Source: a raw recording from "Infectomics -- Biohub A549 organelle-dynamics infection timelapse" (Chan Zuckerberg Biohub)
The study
The archive collects 3D timelapses of live A549 human lung adenocarcinoma cells carrying fluorescent organelle reporters, imaged on the Mantis label-free and light-sheet microscope, either uninfected or infected with Zika or dengue virus.

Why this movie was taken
It is one of four fields from well B2, given dengue virus at MOI 5; four uninfected fields from well B1 are the control. Fields of one well may overlap, so they are not independent replicates. The recording was not chosen for what it shows and may be uneventful. Top panel: light-sheet fluorescence, green = H2B (nucleus), magenta = CAAX (plasma membrane). Bottom panel: label-free phase of the same field, one plane. There are 125 frames, 10 min apart, from 3 h to 23.67 h after infection (taking the archive's 'hours post perturbation' as the first frame); virus addition is not filmed. Scale 0.191 µm per pixel. Fluorescence is a projection that may not span the cells' whole depth, shown at fixed contrast with gamma 0.7; the brightest parts can saturate. Bleaching, drift and focus are uncorrected. No channel reports which cells are infected, and virtual-stain predictions are not shown.

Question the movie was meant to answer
How, if at all, do the nuclei, plasma membrane and overall form of cells in a dengue-treated well change over this period, compared with uninfected cells?

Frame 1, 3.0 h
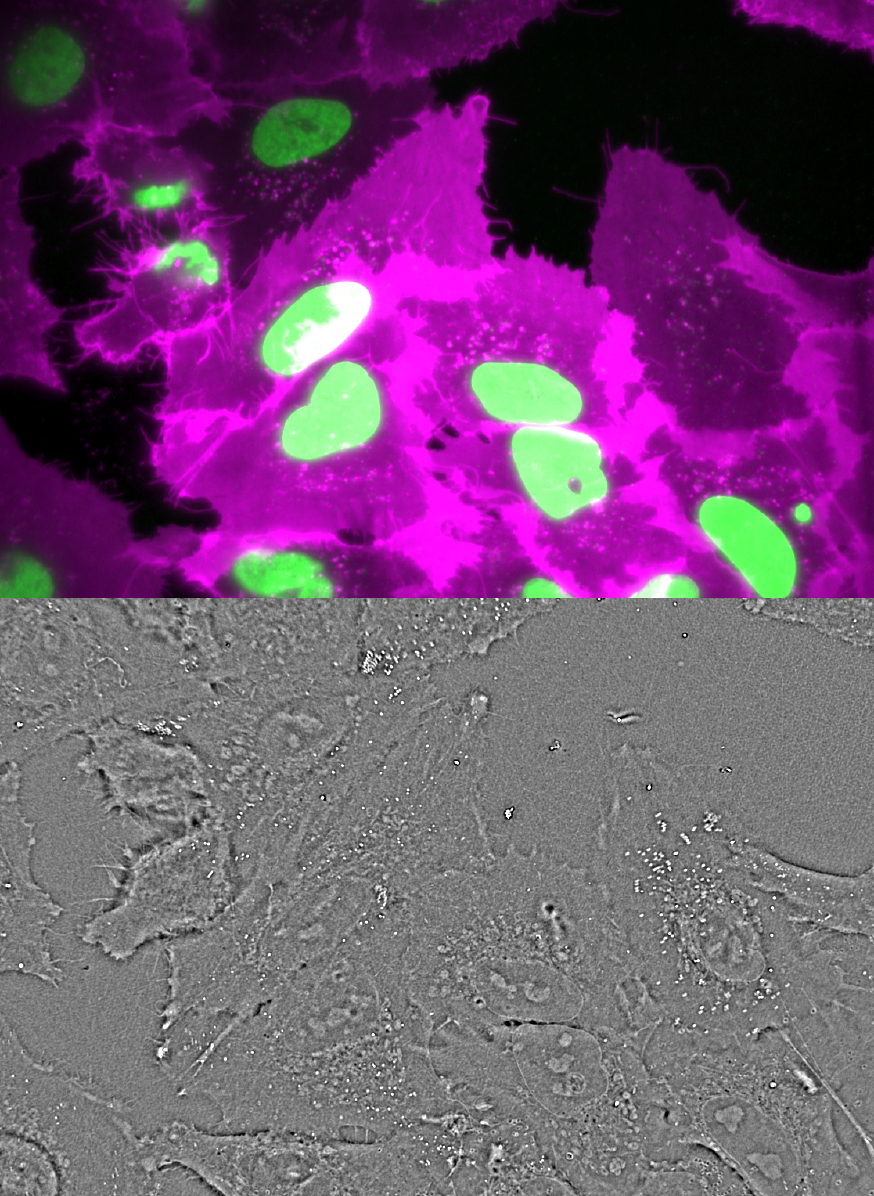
These are A549 lung adenocarcinoma cells, an epithelial-derived line that spreads flat, crawls and divides on the substrate. H2B marks chromatin, and CAAX marks the plasma membrane and some internal membranes. In other work, dengue virus enters by endocytosis, then translates and copies its RNA on remodelled ER in the cytoplasm. The nucleus and cell surface would therefore report infection only indirectly, through changes in shape, adhesion, division or survival. At 3 h, entry and early translation are probably under way in some cells, but nothing here identifies which.

The culture looks healthy and is still cycling. Most cells are well spread, with broad overlapping lamellae, short spiky protrusions at free edges and open substrate between them. CAAX-positive puncta near the nuclei are probably endosomal or Golgi-derived vesicles. Phase resolves distinct nucleoli in smooth interphase nuclei. At the left, two neighbouring small cells hold compact, intense H2B masses and bristle with thin membrane fibres, most likely sister cells finishing mitosis and re-spreading.

The population already varies: H2B levels differ widely, and one spread cell on the right has a nucleus in phase but no evident H2B. An indented nucleus, another with a hole in its H2B, and a probable micronucleus are baseline irregularities common in cancer lines, not evidence of infection.

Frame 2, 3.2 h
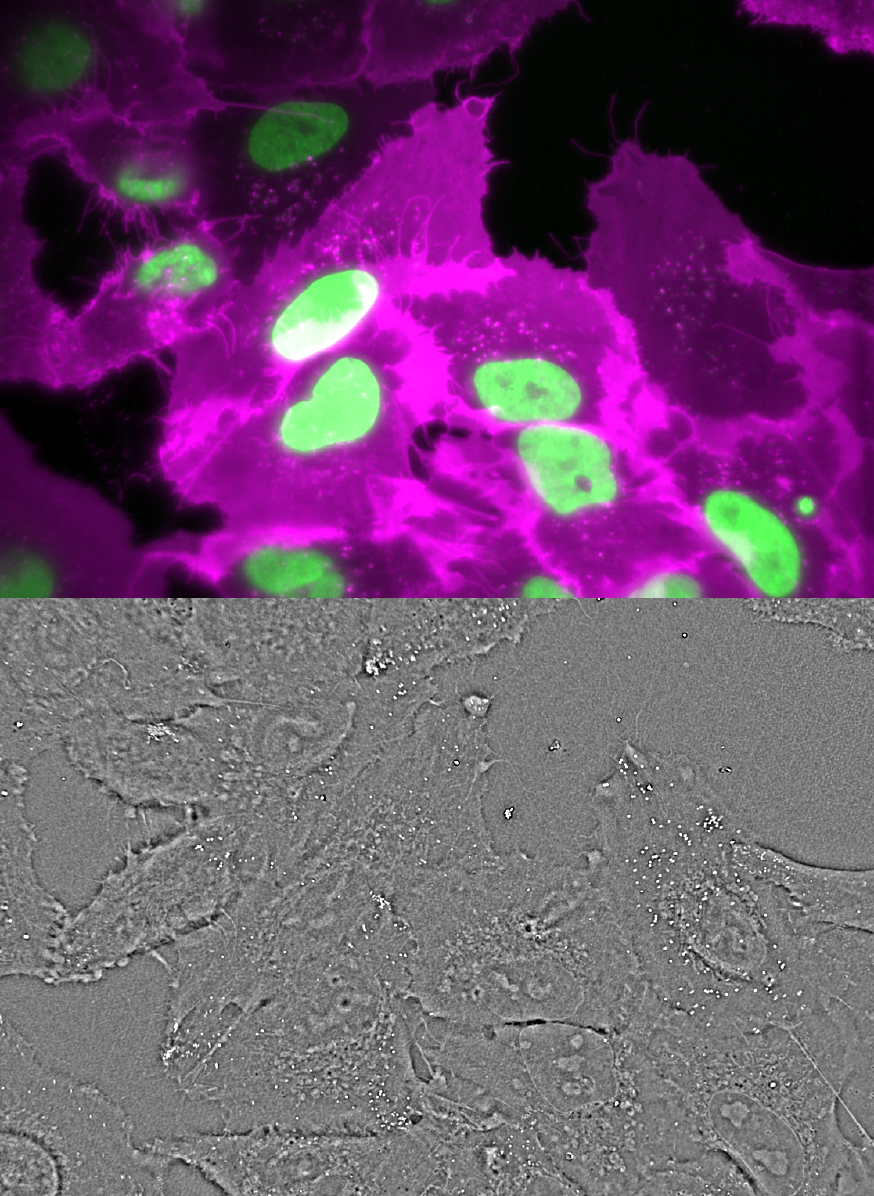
The two small cells on the left are leaving mitosis, which strengthens the reading of them as sisters. In ten minutes the lower one's compact, curved H2B mass has opened into a wider, mottled, rounder nucleus (about 73 to 93 µm²), while its sister's bar of chromatin has widened from about 33 to 49 µm² and become dimmer and more diffuse. This fits telophase to early G1, when chromosomes decondense and the re-formed nuclear envelope imports protein and swells.

Their cell bodies are re-spreading at the same time. The lower sister has stretched into a flatter, elongated shape whose far end now reaches the neighbouring cell across the gap, and many of its membrane fibres have gone. The fibres were probably retraction fibres left by mitotic rounding, which can guide spreading as integrin adhesions and Rac-driven actin protrusion resume.

Elsewhere, the lamellae only remodel locally. Nucleoli now show as H2B-poor areas in the two central nuclei because their H2B signal, clipped at 3.0 h, has bleached back into range; they are not newly formed. A division finishing normally says little about whether these cells are infected.

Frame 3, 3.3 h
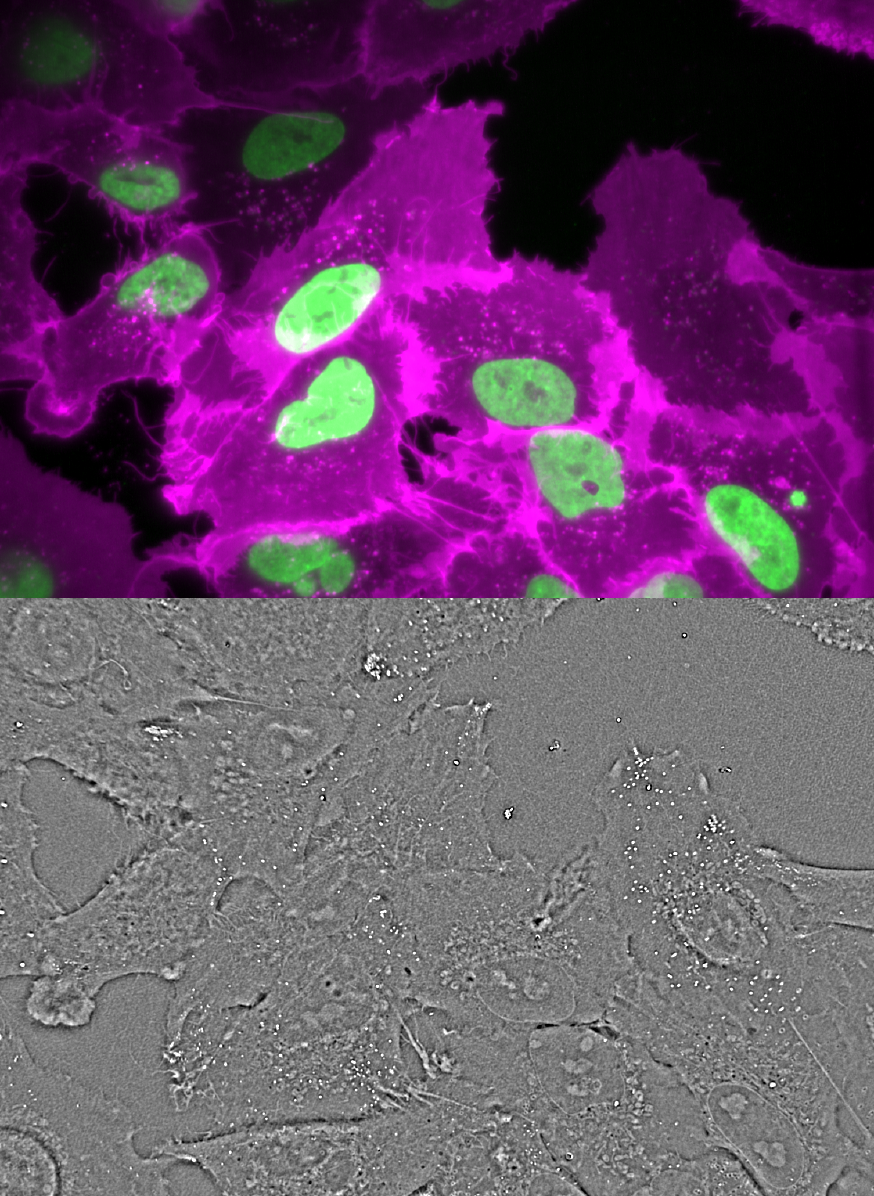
The two sister cells continue into early G1. The upper sister's chromatin bar has opened into an oval nucleus with an H2B-poor slit, and the lower sister's nucleus is rounder and more evenly textured; in ten minutes they have grown to about 104 and 135 µm². This fits continued chromosome decondensation and nuclear import. CAAX-positive puncta now cluster at the lower sister's nuclear indentation and scatter into its cytoplasm. They are probably Golgi and recycling endosomes regrouping around the centrosome, which often sits in such a notch, although a focus change could also reveal them.

Spreading is also active: where the lower sister's far end meets its neighbour, a rounded, membrane-rimmed lobe has pushed into the open gap, and phase shows it as a thick, ruffled mass. Rac-driven actin ruffling is likely, though blebbing is possible and the lobe's owner is uncertain.

The H2B-poor patches and lobes newly visible in several unrelated nuclei are nucleoli and folds that were already there, revealed as clipped H2B signal bleaches into range. Nothing here points specifically to dengue.

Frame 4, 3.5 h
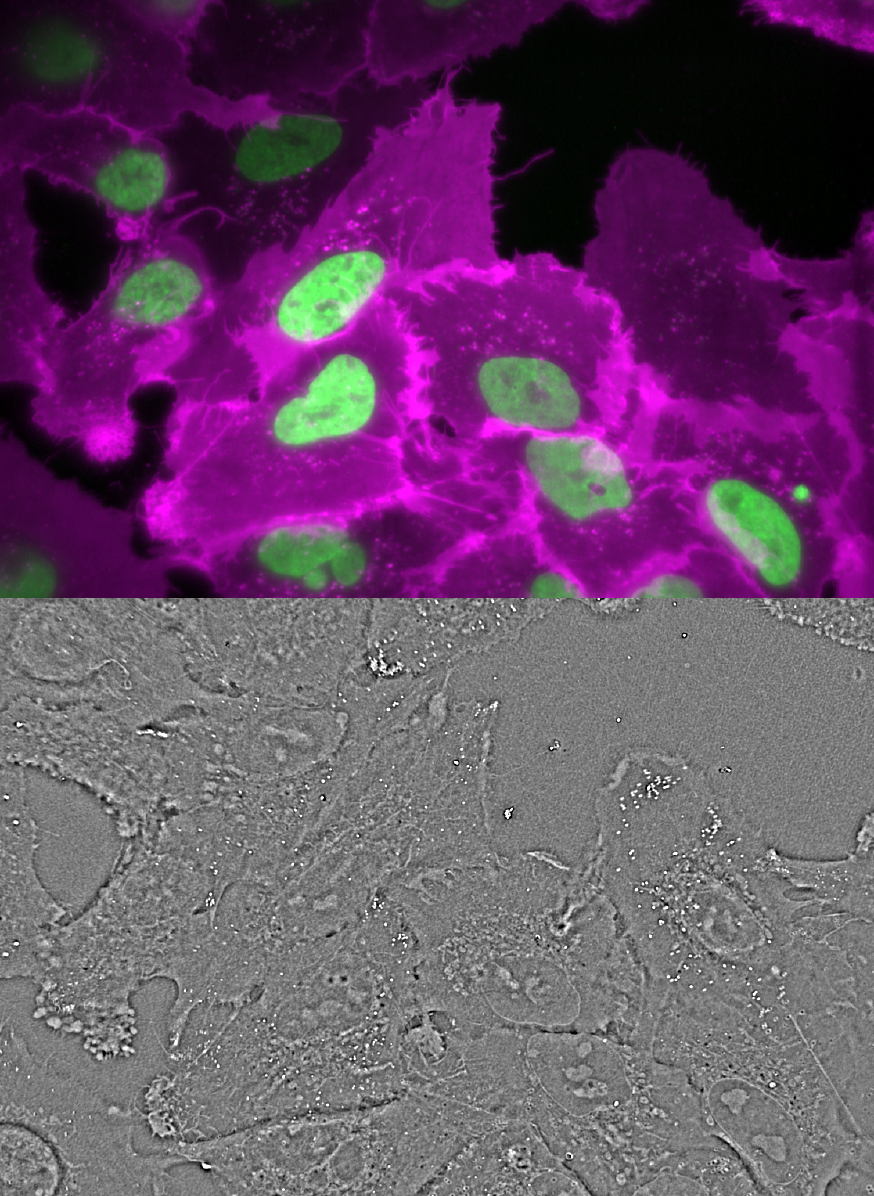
The lower sister is still spreading into the gap, and its edge now looks more like blebbing than ruffling. The smooth-rimmed lobe has given way to a broader front that phase resolves as a grape-like cluster of small round beads, matched by frothy, intense CAAX. Such beads form when cytoplasmic pressure pushes membrane off the actin cortex, and blebbing of this kind is common while cells respread after mitosis. Fine folded ruffles could still contribute. A similar frothy knot has appeared at the corner of the large neighbour facing the same gap, so this is not unique to the newborn cell.

The upper sister's nucleus has rounded up and its H2B-poor slit has gone, consistent with continued early-G1 expansion, though rotation or focus could contribute. The lower sister's puncta no longer cluster at the notch, which weakens the Golgi regrouping idea.

Between the central cells, protruding membrane has nearly closed a small gap. None of this distinguishes infection from normal motility.

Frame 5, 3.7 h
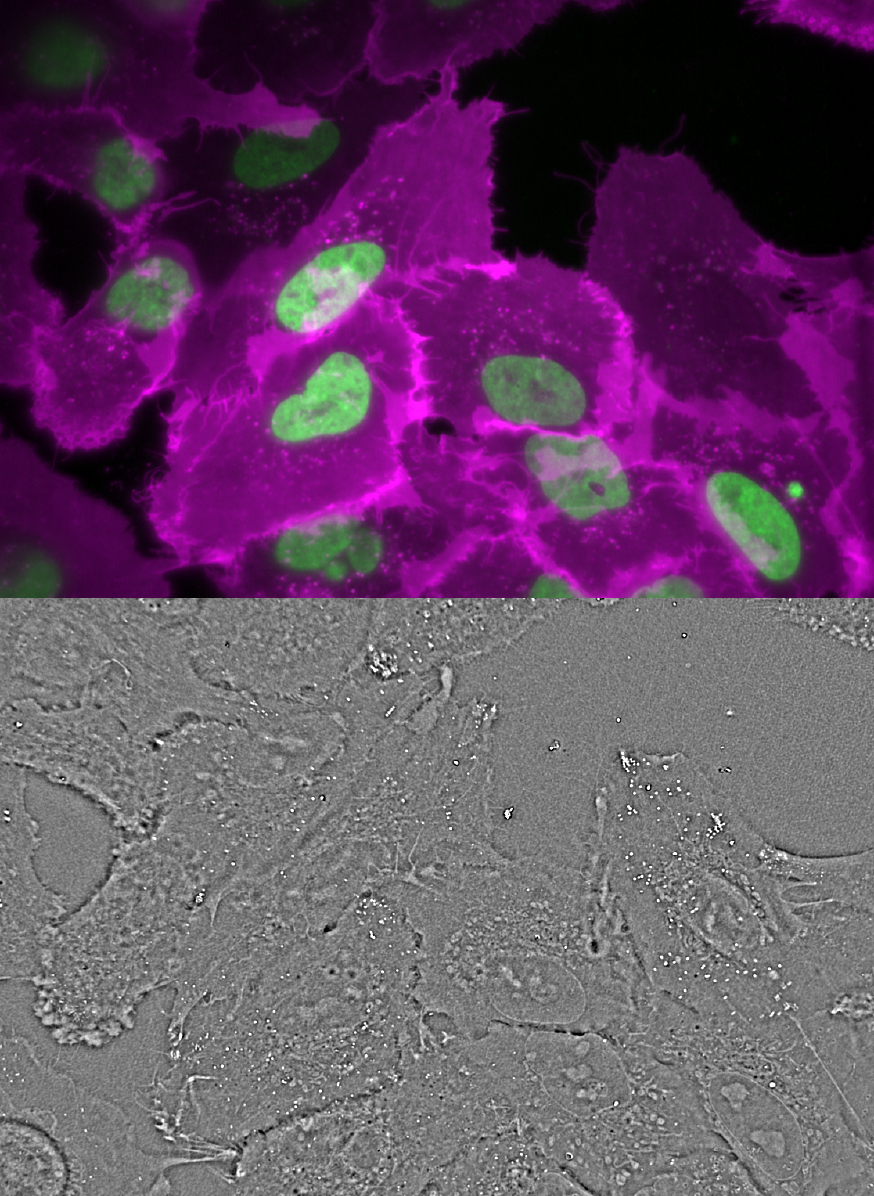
The lower sister has flattened its blebbing tip into a broader, smoother lamella, with CAAX-positive puncta scattered behind the margin. Phase still shows a beaded rim, so blebbing has probably subsided rather than stopped. Rebuilding of the actin cortex and new adhesions would favour this shift as the cell respreads. At the large neighbour's corner, the frothy knot has given way to thin loops, and phase shows tapering fibres, which look more like folded ruffles or retraction fibres than blebs.

Among the central cells, a sharply bounded CAAX patch now covers about half of the upper bright nucleus, and a similar band widens over the nucleus to its lower right. A neighbour's lamella sliding over or beneath these cells is likely, although folding or a shift in imaging depth could contribute. The small central gap has reopened, so its near-closure was only transient.

The lower sister's nucleus keeps swelling, from about 152 to 167 µm², as expected of early G1; the upper sister's dips slightly (117 to 109 µm²), which rotation could explain. These are ordinary motile and post-mitotic behaviours and do not indicate infection.

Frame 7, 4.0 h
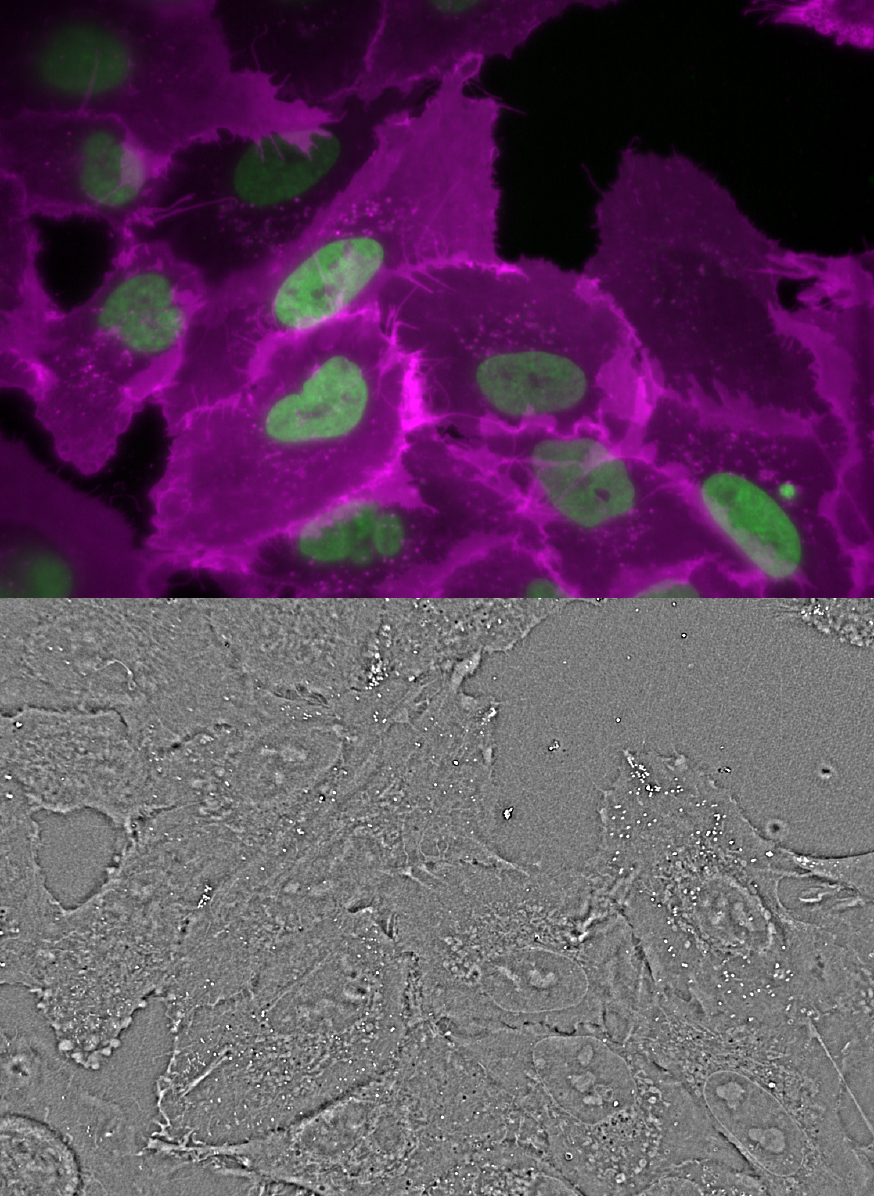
The two sisters are still respreading, and the lower one is becoming polarized. Its broad front has narrowed into a tongue that reaches about 6 µm further into the gap, while the flank beside the large neighbour has drawn back. Phase now shows only a short row of beads at the tip. This supports blebbing giving way to a stiffer cortex and more localized, probably Rac- and adhesion-driven protrusion. On the other side, the upper sister's sheet appears to have advanced, shrinking the open space between the sisters from about 220 to 140 µm².

Over the upper bright central nucleus, the CAAX patch has thinned and lost its sharp edge, and the band over the nucleus to its lower right has shrunk. Meanwhile, a toothed lamellar margin has moved across the dim nucleus above. Changes in opposite directions favour neighbours sliding over or beneath one another more than a single focus shift. The small central gap has almost closed again.

Both sister nuclei keep growing, to about 132 and 180 µm², while the older central nuclei do not, so this is early-G1 swelling and not a change in imaging. The rest remains ordinary motility, with no recognizable sign of infection.

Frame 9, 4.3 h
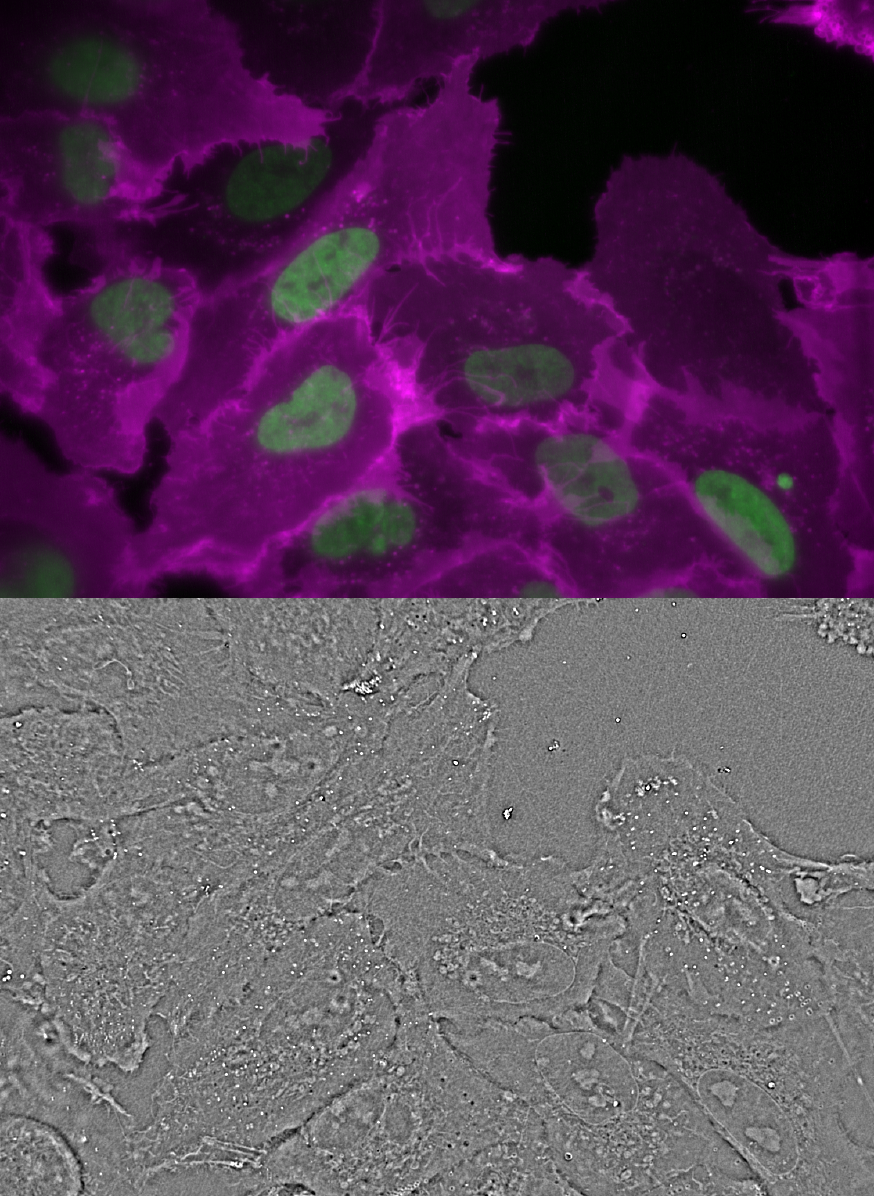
The respreading sisters have nearly closed the open substrate between them. A ruffled mass appeared there in phase at about 4.2 h, and by 4.3 h only a narrow remnant is left, so lamellar protrusion is probably filling it, though which sister owns the leading sheet is unclear. The lower sister's tongue has flattened into a broader lobe. Its flank briefly met the large neighbour, enclosing a small hole, then separated again, suggesting the contact did not mature into a stable junction.

The lower sister's nucleus has deepened its notch into two unequal lobes beside a CAAX-rich fold. Cytoskeletal forces on a soft early-G1 nucleus or uneven envelope reassembly could cause this; rotation might exaggerate it.

The large neighbour's pointed corner has drawn back, leaving thin fibres, while its opposite margin has gathered into a star of membrane fibres, probably retraction fibres under tension. The CAAX sheet over the upper bright nucleus has nearly cleared, supporting transient overlap between cells. None of this identifies infection.

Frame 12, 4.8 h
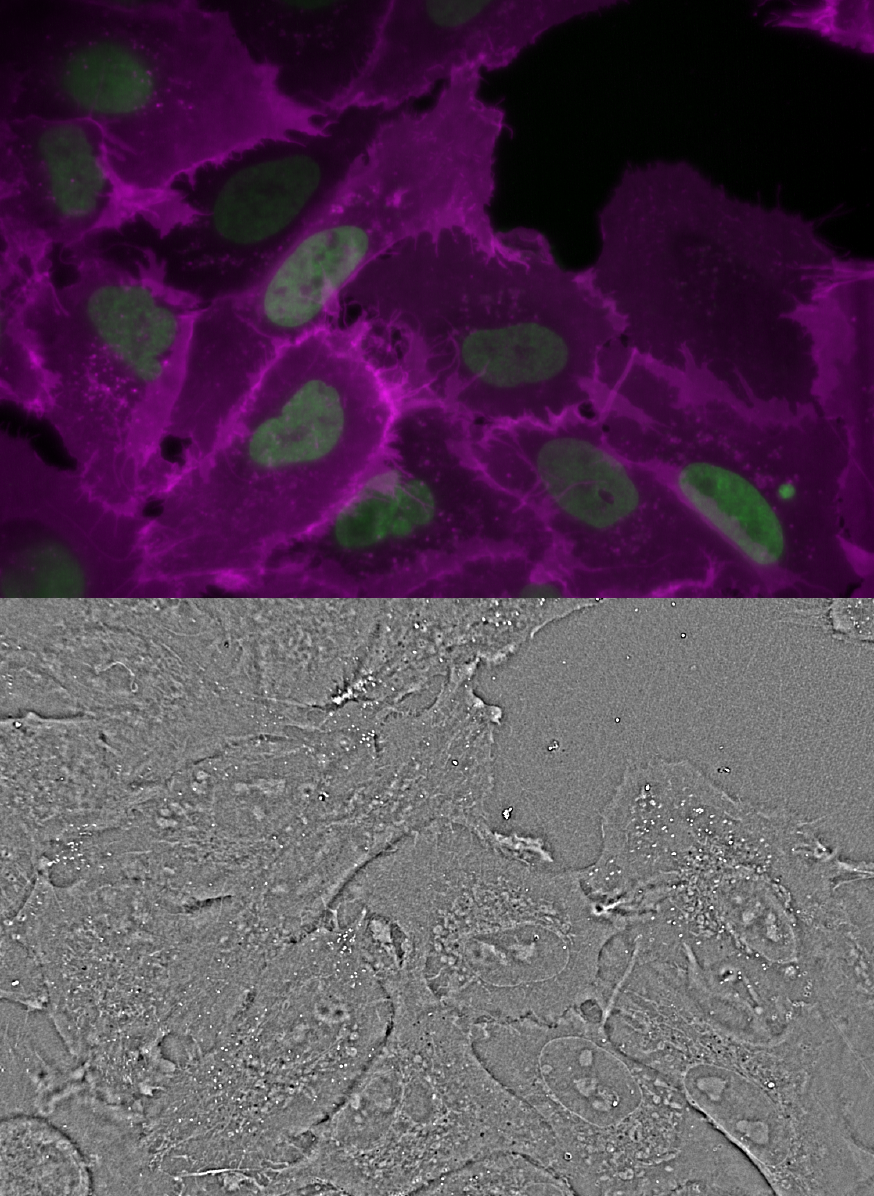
The cells are closing some gaps while pulling apart elsewhere. The lower sister and its large neighbour have brought their margins together step by step, reducing the open channel between them to a few small pores. The remnant between the two sisters is also almost gone. This contact has so far outlasted the earlier brief touch, though without a junction marker we cannot say that cadherin adhesion has formed.

On its far side the same large neighbour, which carries the indented nucleus, does the opposite. Its dense shared border loosens from 4.5 h into curled CAAX fibres around small holes, and phase shows a ruffled knot there by 4.7 h. Actomyosin contraction pulling on retraction fibres is likely. Beside it, the upper bright cell's margin draws back into comb-like teeth while its dimmer neighbour pushes a ruffling lobe onto free substrate.

The lower sister's nucleus has lengthened but keeps its notch and two unequal lobes, so the lobing is a lasting shape and not a momentary view. At about 200 µm² its growth is levelling off, while its sister's nucleus reaches about 150 µm². None of this is specific to infection.

